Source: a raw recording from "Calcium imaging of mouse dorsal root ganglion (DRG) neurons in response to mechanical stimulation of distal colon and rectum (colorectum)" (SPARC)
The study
The authors keep ganglia from T12 to S1 connected to the colorectum ex vivo, in warm Krebs solution, and record responses to distension, mucosal shear and chemicals, to characterise colorectal sensory neurons and map where they lie.

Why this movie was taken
It is one of many routine recordings, not chosen for what it shows. It films the L2 ganglion of a male mouse, 20.7 weeks, zymosan group (treatment not explained in the record). VGLUT2 sensory neurons express GCaMP6f, which brightens when calcium rises. Judging by the file name, the stimulus is probably graded colorectal distension (15 to 60 mmHg); onset times are not recorded. 'Lyr2' may mean a second focal layer, but this is not stated. Top: widefield fluorescence, reduced in size. Bottom: the same field, aligned, showing each spot's rise over its baseline relative to its surroundings (black none, white 4%), lightly smoothed. It hides field-wide changes; focus shifts, movement, debris or dust can light it up. 175 frames, 0 to 34.8 s, one kept in 12, so brief events can be missed. Scale is not recorded. Only a small share of the neurons serve the colon.

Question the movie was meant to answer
Do any neurons in this ganglion change their calcium signal during the stimulus and, if so, which and when?

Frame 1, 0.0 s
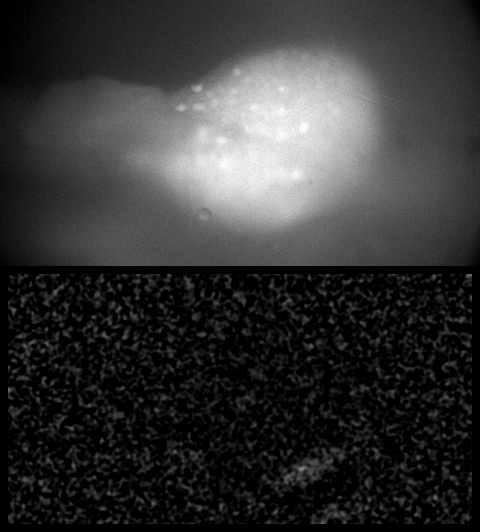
The L2 dorsal root ganglion holds the cell bodies of sensory neurons whose single axon splits, one branch running to peripheral tissue and the other to the spinal cord. The ganglion appears as a bright, rounded swelling that narrows on one side into what is probably nerve or root. Colonic afferents are a small minority here; most neighbours serve other targets and should ignore the bowel. When distension stretches the colon wall, mechanosensitive endings depolarise and fire. Spikes that invade the soma open voltage-gated calcium channels, so GCaMP6f brightens within a fraction of a second and fades more slowly as calcium is cleared. The probable graded distension tests which somata do this, and at what pressure. Zymosan can sensitise colonic afferents in other work, but one ganglion cannot show that.

At this moment the neurons appear to be at rest. A score or so of somata stand out, mostly toward the nerve end and centre, but steady brightness may reflect more indicator, higher resting calcium or sharper focus, not firing. None of them shows a distinct rise over baseline. The only coherent rise is an elongated patch along the ganglion's margin, much larger than a soma, so probably slight tissue movement or drifting material rather than a neuron's response.

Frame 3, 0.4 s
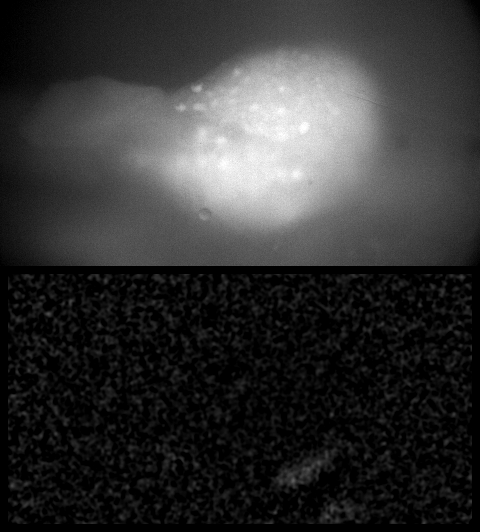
The neurons remain at rest: over these 0.4 s no soma, including the bright group toward the nerve end, rises above its own baseline. Their unchanged brightness fits steady indicator level and resting calcium, with no detectable spike-driven calcium entry. It does not exclude isolated action potentials, because one spike may admit too little calcium to show in widefield, where light from deeper cells dilutes each soma's signal. The stimulus may not have begun, or these cells may not serve the colon; the frames cannot separate the two.

The elongated patch on the ganglion's margin persists with little change, beside a darker band and a fainter second patch lying beyond the tissue edge. A signal that extends outside the ganglion cannot come from its somata, which strengthens the earlier reading of slight movement, focus change or drifting material rather than calcium.

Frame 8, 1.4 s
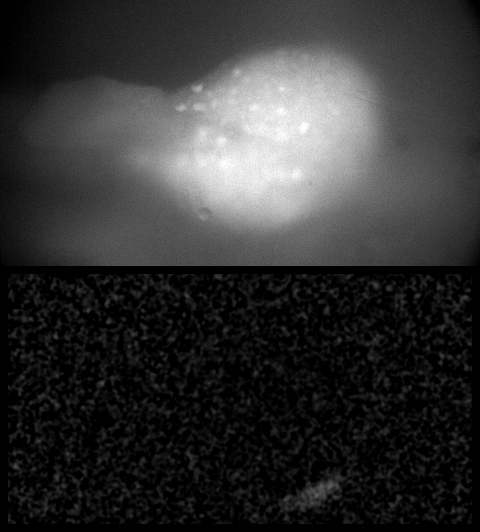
The sensory neurons still show no response: through this second no soma-sized spot rises above baseline and persists, and the bright cells near the nerve end keep their positions and brightness. Resting calcium therefore looks steady. If distension has begun, it has not yet driven enough spiking in any resolved soma to register here.

The only change is at the ganglion's margin, and it behaves like displacement. The elongated patch holds until about 0.8 s and nearly vanishes at 1.0 s. By 1.2 to 1.4 s a similar streak has appeared just outside the tissue edge, roughly where the darker band lay. A neuron's calcium signal would rise and decay over a fixed cell body, whereas this one swaps bright for dark across a boundary. Probably a strand of connective tissue or loose material, or the edge itself, is swaying in the flowing Krebs. A tug from the attached colon is possible, but this does not date the stimulus.

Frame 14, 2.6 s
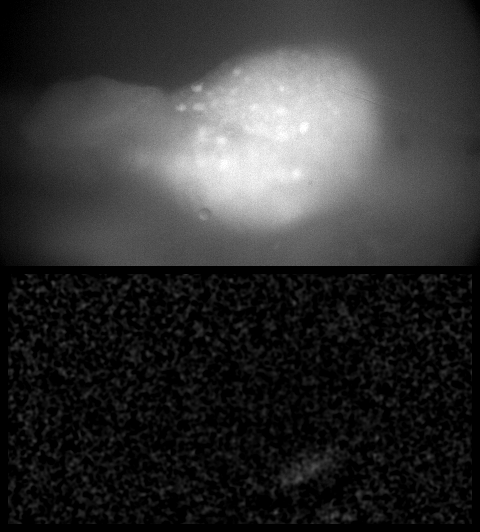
The sensory neurons stay at rest through 2.6 s: no soma-sized rise appears over any cell body and persists, including the bright group near the nerve end. If distension has begun, it has not yet produced detectable calcium entry in the resolved somata.

The ganglion's margin shows that the earlier displacement has reversed. The streak just outside the tissue holds until 1.8 s and breaks up at 2.0 s. From 2.2 s the elongated patch re-forms on the ganglion's edge, with a faint second patch beyond it, restoring the opening pattern. This return strengthens the case for back-and-forth movement and weakens the case for debris drifting through once. The edge or an attached strand is probably swaying with the Krebs flow, perhaps with pump pulses. Spontaneous colonic contractions tugging on the nerve are possible, but roughly one cycle in about 2 s would be fast for them. One cycle cannot establish a rhythm.

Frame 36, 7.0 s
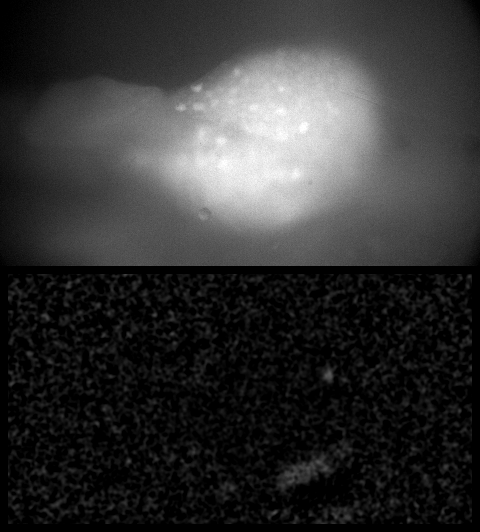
One sensory neuron has begun to respond. In the half of the ganglion away from the nerve end, calcium starts to climb over one fixed, soma-sized spot at about 5 s, is visible by 5.6 to 5.8 s and is well raised at 7.0 s. A rise spread over two seconds suggests calcium accumulating from repeated spikes rather than one action potential. The cell is inconspicuous in the raw view and brightens by only 1 to 2%, probably because light from surrounding tissue dilutes it. The bright somata stay flat, so resting brightness does not predict activity.

The margin swings outward at 5.0 s and is back by about 6.0 s, while the neuron goes on brightening in place, so that sway does not explain its signal. At nearly the same time, from 5.2 to 5.6 s, the whole ganglion shifts sideways by a few hundredths of a soma's width and stays there. A pressure step pulling on the attached nerve could do this, which would make the neuron a candidate distension-sensitive afferent. Spontaneous firing that happens to coincide remains possible.

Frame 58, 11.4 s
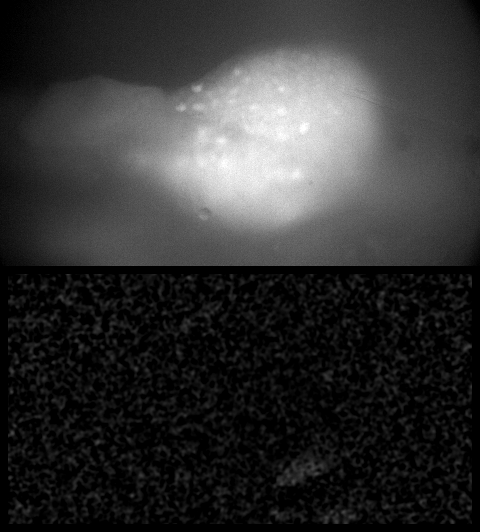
The responding neuron's first calcium transient ends, and a second rise is probably starting. Calcium falls from about 7.4 s, is near half its peak by 8.5 s and comes close to baseline only at about 10 s, so the whole transient lasts about 5 s. A fall this gradual fits firing that slowed or stopped, followed by pumping and buffering of the calcium that remained. From about 10.5 to 11 s the signal over the same soma climbs again, reaching roughly half its earlier peak by 11.4 s, although the spot is still faint.

The whole ganglion slides back at about 9.8 to 10.0 s, after a hold of nearly 5 s. Related colorectal recordings used 5 s pressure steps (PMC6513768), so this hold may be one such step. If so, the neuron's calcium was already falling while pressure was held, as in an adapting afferent, and it begins to rise again before the ganglion moves a second time. That second rise looks more like spontaneous firing.

No other soma responds convincingly. A diffuse patch at the margin toward the nerve end is present by 8.6 s and fades by about 10.2 to 10.6 s; it is broader than a soma and lies near an adhering particle, so tissue movement is likelier.

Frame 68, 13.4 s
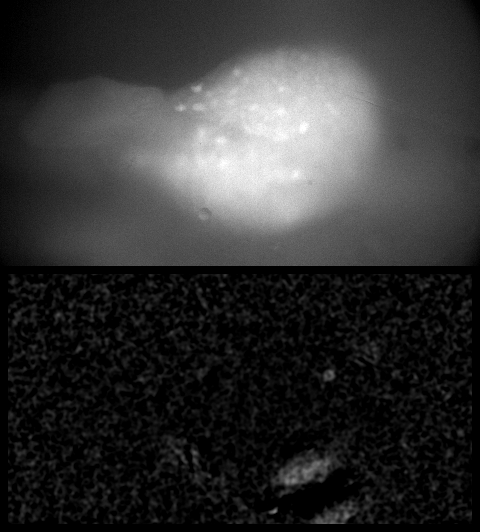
The responding neuron drives its calcium up again, and this time the rise is held. The climb that began at about 11 s is steepest from 11.4 to 12.2 s, and the signal then stays on a plateau through 13.4 s, about as high as the first peak. Spiking is probably continuing at a rate that keeps entry level with clearance. By 13.0 to 13.4 s the spot becomes a small ring, as expected if GCaMP6f fills the cytoplasm but is largely kept out of the nucleus, though movement could accentuate it.

From about 11.7 to 12.2 s the whole ganglion shifts sideways again, farther than before, and holds. If this is a second, larger pressure step, it may have strengthened the discharge, but it did not start it, because calcium was already rising. The margin swings outward at 11.6 to 12.6 s and returns while the neuron stays bright, so sway does not explain its signal. At 13.4 s striped patches appear at several edges, marking a jolt. No second soma responds convincingly.

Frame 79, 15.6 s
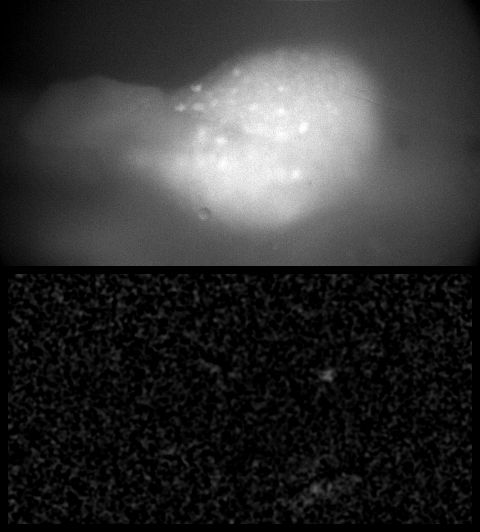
A second neuron probably joins the first. In the group near the nerve end, calcium rises over a faint soma-sized spot from about 13.4 s to 14.6 s, to somewhat under half the first neuron's increase, and is still raised, though weaker to the eye, at 15.6 s. Its onset falls close to the jolt at 13.4 s, but it keeps climbing after the striped edge patches fade by about 14.2 s, which favours calcium over displacement. Low-rate spiking that slightly outpaces clearance would give a rise this small.

The first neuron holds its calcium up in every frame. Its signal is highest near 13.8 s and a little lower by 15.6 s, so firing may be easing slightly. The plateau has now lasted more than 3 s, and the earlier transient had fallen by half within little over a second of its peak, so continued spiking must be balancing pumps and buffers. The ring seen at 13.4 s comes and goes, so it is weak evidence for a nucleus that excludes the indicator.

The whole ganglion stays in its displaced position throughout. Stripes return at 15.2 to 15.4 s and the marginal patch collapses at 15.6 s, while the first neuron's signal persists.

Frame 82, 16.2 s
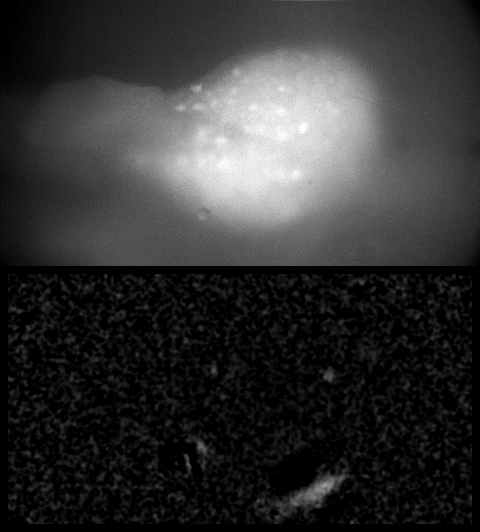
A third neuron probably starts to respond. In the same group near the nerve end, a compact spot brightens abruptly between 15.4 and 15.8 s and holds to 16.2 s. It lies on a soma faintly visible at rest, about two cell widths from the neuron that began to brighten at 13.4 s. Its onset coincides with renewed stripes at the nearby margin, so a slight shift of the cell could contribute; it must outlast the jolt to count as calcium.

The second neuron's signal is weaker to the eye but not gone. The first keeps its calcium raised over the same fixed soma, about 5 s after this rise began, so ongoing spiking still offsets clearance.

The opposite margin is in an intermediate, smeared position at 15.8 s and swings fully outward by 16.2 s. A single swing building over about half a second suits a mechanical jolt better than slow drift.

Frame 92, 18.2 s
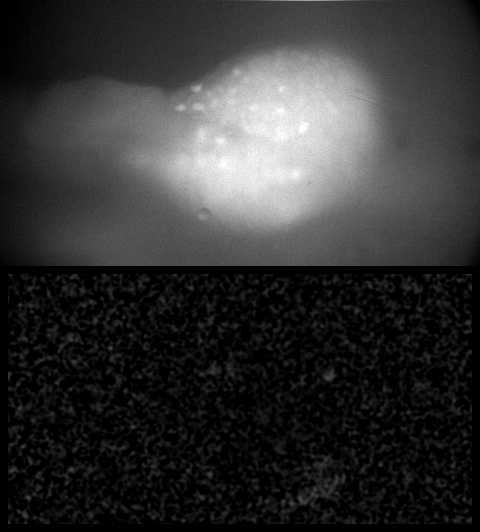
All three neurons keep their calcium raised. Near the nerve end the two weaker cells flicker against noise, now one clearer and now the other, but averaged over each soma both stay above baseline throughout; they are easiest to see together at 17.6 to 17.8 s. Stripes at the adhering particle are largely gone by 17.2 s and both signals outlast them, which favours low-rate firing over a passing jolt. Nearby bright somata do not brighten with them, so a general focus change is unlikely, although a local one is not excluded.

The first neuron's rise has now lasted more than 7 s but is slowly shrinking. By 18.2 s it has lost roughly a fifth to a third of its peak, so firing is probably slowing. A slowly adapting afferent or a fading spontaneous discharge would both look like this.

The whole ganglion slides back at about 16.3 to 17.0 s and shifts again, farther still, at about 18.1 s. None of the three neurons changes visibly with the return, so their calcium does not simply follow tissue position, or pressure if that is what moves the ganglion.

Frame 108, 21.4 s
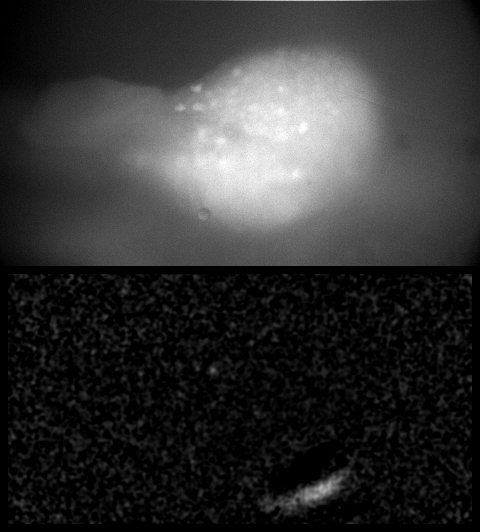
The first neuron's long discharge ends. Its slowly fading calcium falls by about half between 19.2 and 19.6 s, then tails off over another second or two, leaving only a small residue at 21.4 s. The rise has lasted over 8 s. An abrupt drop followed by a slow tail fits spiking that slows sharply, leaving pumps and buffers to clear the rest. The whole ganglion stays displaced from 18.1 s onward, so if that marks a held pressure step, the neuron falls silent during the hold rather than on its release. Adaptation or the end of a spontaneous burst would explain this.

The loss is unlikely to be movement: the margin lies outward both before and after the drop, and the spot does not return when the margin moves inward at 20.2 to 20.4 s.

The two weaker neurons near the nerve end remain raised, even while the margin is inward. One is only a faint smear until it becomes compact and clearer at 21.4 s, as the margin swings strongly outward, so movement may be exaggerating a real, low signal.

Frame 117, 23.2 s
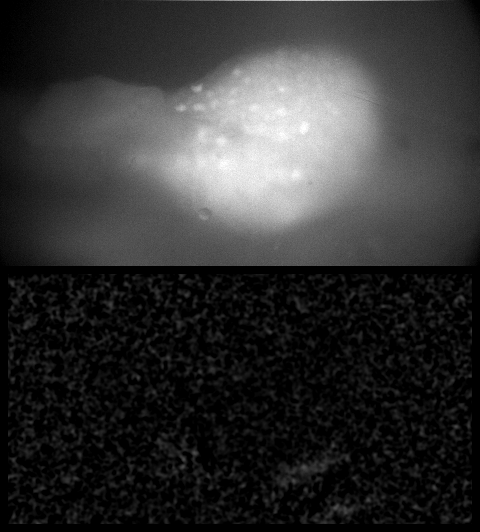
The two weaker neurons near the nerve end stay slightly active while the first remains near baseline. The compact spot is clearest at 21.4 to 21.6 s and dims from 22.0 s, but averaged over the soma it never returns to its resting level. It dims as the outward swing eases, so movement probably enlarged its peak; the part that remains is better explained by low-rate spiking.

The whole ganglion, displaced since about 18.1 s, slides back at 22.9 to 23.2 s after another hold of nearly 5 s. The neurons show no burst at this return. Regular holds of this length suit stepped stimulation better than drift or perfusion, and the first neuron, silent since about 20 s, did not fire through the end of this one.

At 23.2 s a diffuse patch appears near the adhering particle as the margin reverses, consistent with tissue movement rather than a neuron's response.

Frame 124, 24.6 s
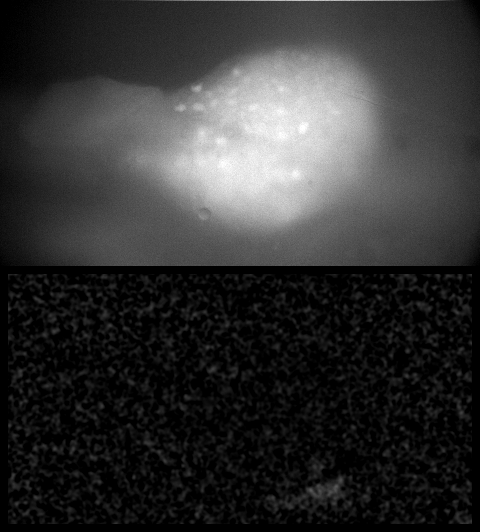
The two weaker neurons near the nerve end remain active, and the timing now argues against movement. Both spots are visible side by side from about 23.4 to 24.4 s, while the margin lies inward and the whole ganglion is back near its resting position. When the tissue lay in this same position earlier, before 13 s, neither soma was raised; now one is about 1% above its starting level and the other somewhat less. Low-rate spiking, with entry slightly outpacing clearance, explains this better than displacement. A small lasting focus change at these two cells is not excluded, but neighbouring somata do not share it.

Stripes beside the adhering particle mark a jolt at the onset and are gone by 24.0 s, while the spots remain. Both are hard to see at 24.6 s, as the margin swings outward, although their average stays raised.

The first neuron stays near baseline, so its discharge has not resumed.

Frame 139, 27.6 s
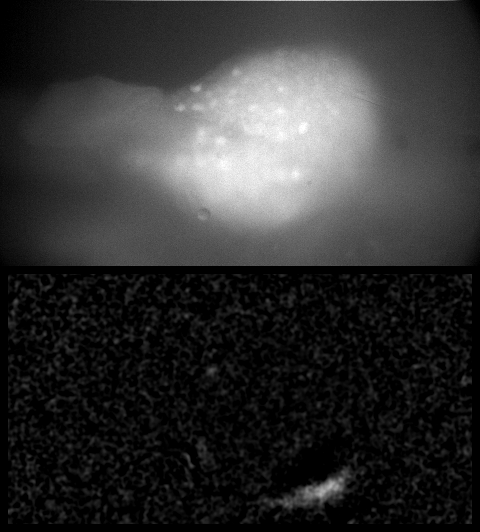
The two weaker neurons near the nerve end continue to fire at a low rate, while the first stays silent. One spot fluctuates, faint from 25.0 to 26.8 s and compact again at 27.2 to 27.6 s; the other is hard to see but its soma average stays raised. Repeated spikes could hold calcium at this slight level.

From about 24.6 s the whole ganglion shifts sideways once more, farther than in the three earlier holds, and stays displaced. If the growing shifts are rising pressure steps, this would be the highest, yet no neuron begins a new response at its onset. The clearer of the two weak cells even dips at about 25.2 s, soon after the margin's own outward swing at 24.8 s. Movement therefore does not drive its signal consistently.

The margin is indistinct around 25.2 to 25.8 s, then swings strongly outward at 27.2 to 27.6 s as the spot sharpens, and stripes beside the adhering particle at 27.6 s mark a further jolt. Part of that sharpening may be displacement. The first neuron does not brighten in this swing, so displacement alone does not recreate its earlier transients.

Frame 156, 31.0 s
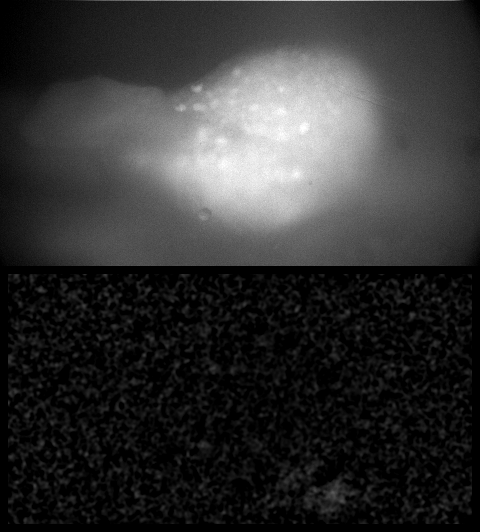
The clearer of the two weak neurons reaches its strongest signal, while the other begins to fade. The compact spot near the nerve end is brightest at about 28 s and again at 30.0 s, up to about 1.5% above its starting level, and dims by 31.0 s without losing its rise. Continued low-rate firing would do this. The two brightest moments match the strongest outward swings of the margin, at 28.0 and 30.4 s, so displacement probably adds to them, but the soma stays raised when the margin's streak collapses at 31.0 s. Its neighbour drops from about 28.4 s, is close to baseline from 29 to 30 s and recovers only partly, so its spiking has probably slowed.

The whole ganglion slides back at 29.3 to 29.8 s, after a fourth hold of nearly 5 s. The clearer cell keeps its signal through this return, as expected of calcium rather than tissue position. Stripes beside the adhering particle fade at 28.4 to 29.2 s and return by 29.6 s without a matching change in the cell.

The first neuron shows no response through the end of this hold.

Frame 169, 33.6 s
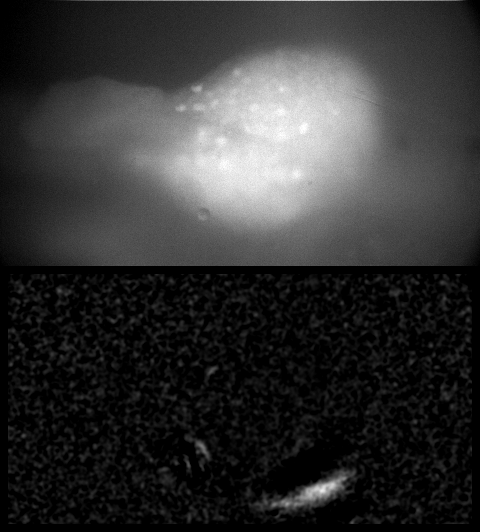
The clearer weak neuron near the nerve end keeps its calcium raised, with little change when averaged over the soma. Its spot looks compact at 31.4 s and 32.2 to 32.6 s and fainter at 31.8 s, but these are small fluctuations about a steady rise of more than 1%. The whole ganglion is back in its resting position, and the margin moves inward at 32.2 s without dimming the cell, so tissue position does not account for the signal. Intermittent spikes that just outpace clearance would fit. Its neighbour is barely above baseline.

At 33.6 s the margin swings strongly outward, stripes reappear beside the adhering particle and the spot becomes elongated, so displacement distorts its shape. Its average brightness does not rise with this swing.

The first neuron stays at baseline despite the jolt.

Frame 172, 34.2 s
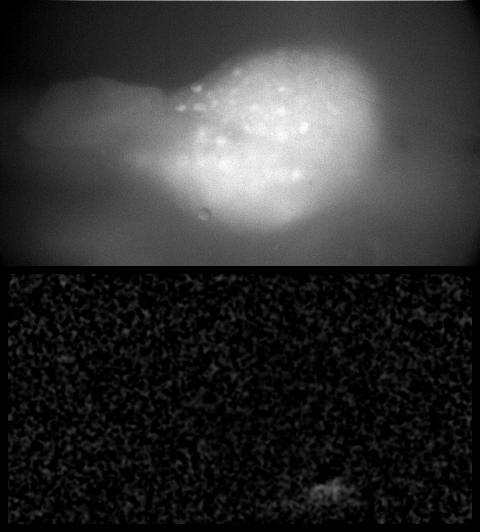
The clearer weak neuron near the nerve end does not visibly change its mean calcium, although its spot loses its compact form. The elongated shape seen at 33.6 s breaks up as the stripes beside the adhering particle and the margin's streak weaken, so that shape was displacement. The soma's average dips slightly but stays about 1% above its starting level at 34.2 s, too high for calcium to have returned to rest. Low-rate firing, or slow clearance after it, would explain what remains.

The margin's streak collapses to a diffuse patch by 34.2 s as the ganglion settles. The first neuron stays near baseline.

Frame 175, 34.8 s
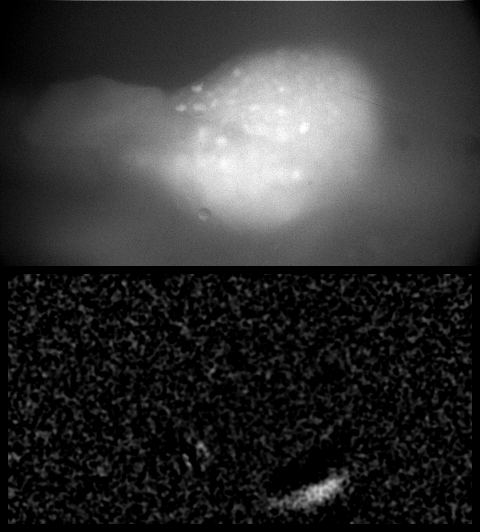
The clearer weak neuron near the nerve end is still slightly raised as the recording ends. Its compact spot is visible again at 34.4 and 34.6 s, in the place where it first brightened near 15.5 s, and its soma average has stayed above the starting level since then. That suggests sustained low-rate firing rather than separate brief bursts. At 34.8 s the spot is only an irregular trace, because background noise rises in the last frame and a strong jolt moves the margin outward. Its neighbour is also slightly above baseline.

The first neuron remains silent. Over the recording it is the most convincing responder, with transients from about 5 to 10 s and from about 11 s to 20 or 21 s. Two cells near the nerve end are probable further responders, beginning at about 13.4 and 15.5 s. None follows each of the four holds of the ganglion, so sensitivity to distension cannot be claimed for any of them.

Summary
Sensory neurons in this ganglion relay signals from peripheral tissue to the spinal cord. When their endings fire, spikes reaching the soma open calcium channels and GCaMP6f brightens; it dims as pumps and buffers clear the calcium. Most somata, including the brightest at rest, stayed at baseline, as expected if few serve the colon. One inconspicuous neuron in the half away from the nerve end fired twice. Its calcium rose from about 5 s, peaked near 7.3 s and was close to baseline by 10 s. It rose again from about 11 s, peaked near 13.8 s, declined slowly, fell by half between 19.2 and 19.6 s and tailed off by about 21 s. Near the nerve end two neurons probably joined, from about 13.4 s and 15.5 s. Their rises were smaller (about 0.7 and 1 to 1.5%) but lasting: one faded after 28 s, the other persisted to the end. The margin swayed irregularly, and the whole ganglion shifted sideways four times.

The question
Partly answered: one neuron clearly changes its calcium signal and two more probably do, at the times above. The weaker two stay raised when the tissue lies where it lay before they brightened, and neighbouring somata do not follow them, which favours calcium over displacement; a local focus change is not excluded. Stimulus times are not recorded, but the ganglion shifted and held at about 5.2 to 9.8, 11.7 to 16.3, 18.1 to 22.9 and 24.6 to 29.4 s, each time farther. These are probably the four pressure steps: related recordings used 5 s steps (PMC6513768), and the other distension recording of this ganglion shows the same shifts at nearly the same times, while its two shear recordings do not. Against this clock, the main responder's first transient starts with the first step, but its second begins just before the second step, outlasts it, ends during the third, and no response follows in the fourth. The two weaker cells start partway through the second hold and keep going between holds. The movie therefore does not show graded coding of pressure.

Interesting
1. The main responder may be spontaneously active. In the other distension recording, a cell at the same place began to brighten at about 2 s, some 3 s before the first shift, and had faded by about 14 s; neither shear recording shows it responding, though one is noisy. Spontaneous discharge is at least as likely as distension coding, and zymosan's part is unknown. Recordings without distension, repeated steps and nerve block would separate these.

2. Two nearby somata near the nerve end became active about 2 s apart. In mice with colitis, coupling through satellite glia increases in these ganglia (PMC4602093), so coupling is conceivable. The staggered onsets suit slow spread or independent firing better than direct electrical coupling. Confidence is low. Gap-junction blockers and a calcium-insensitive marker would test it.

3. The four growing shifts suggest that distension pulls on the ganglion through its nerve, which could provide a stimulus clock where none was saved. The margin's separate, irregular sway is unexplained; perfusion flow is one candidate. Colonic contraction is less likely if this bath contained nifedipine, as in the related protocol (PMC6513768). Recording pressure alongside the images and pausing the pump would test both.

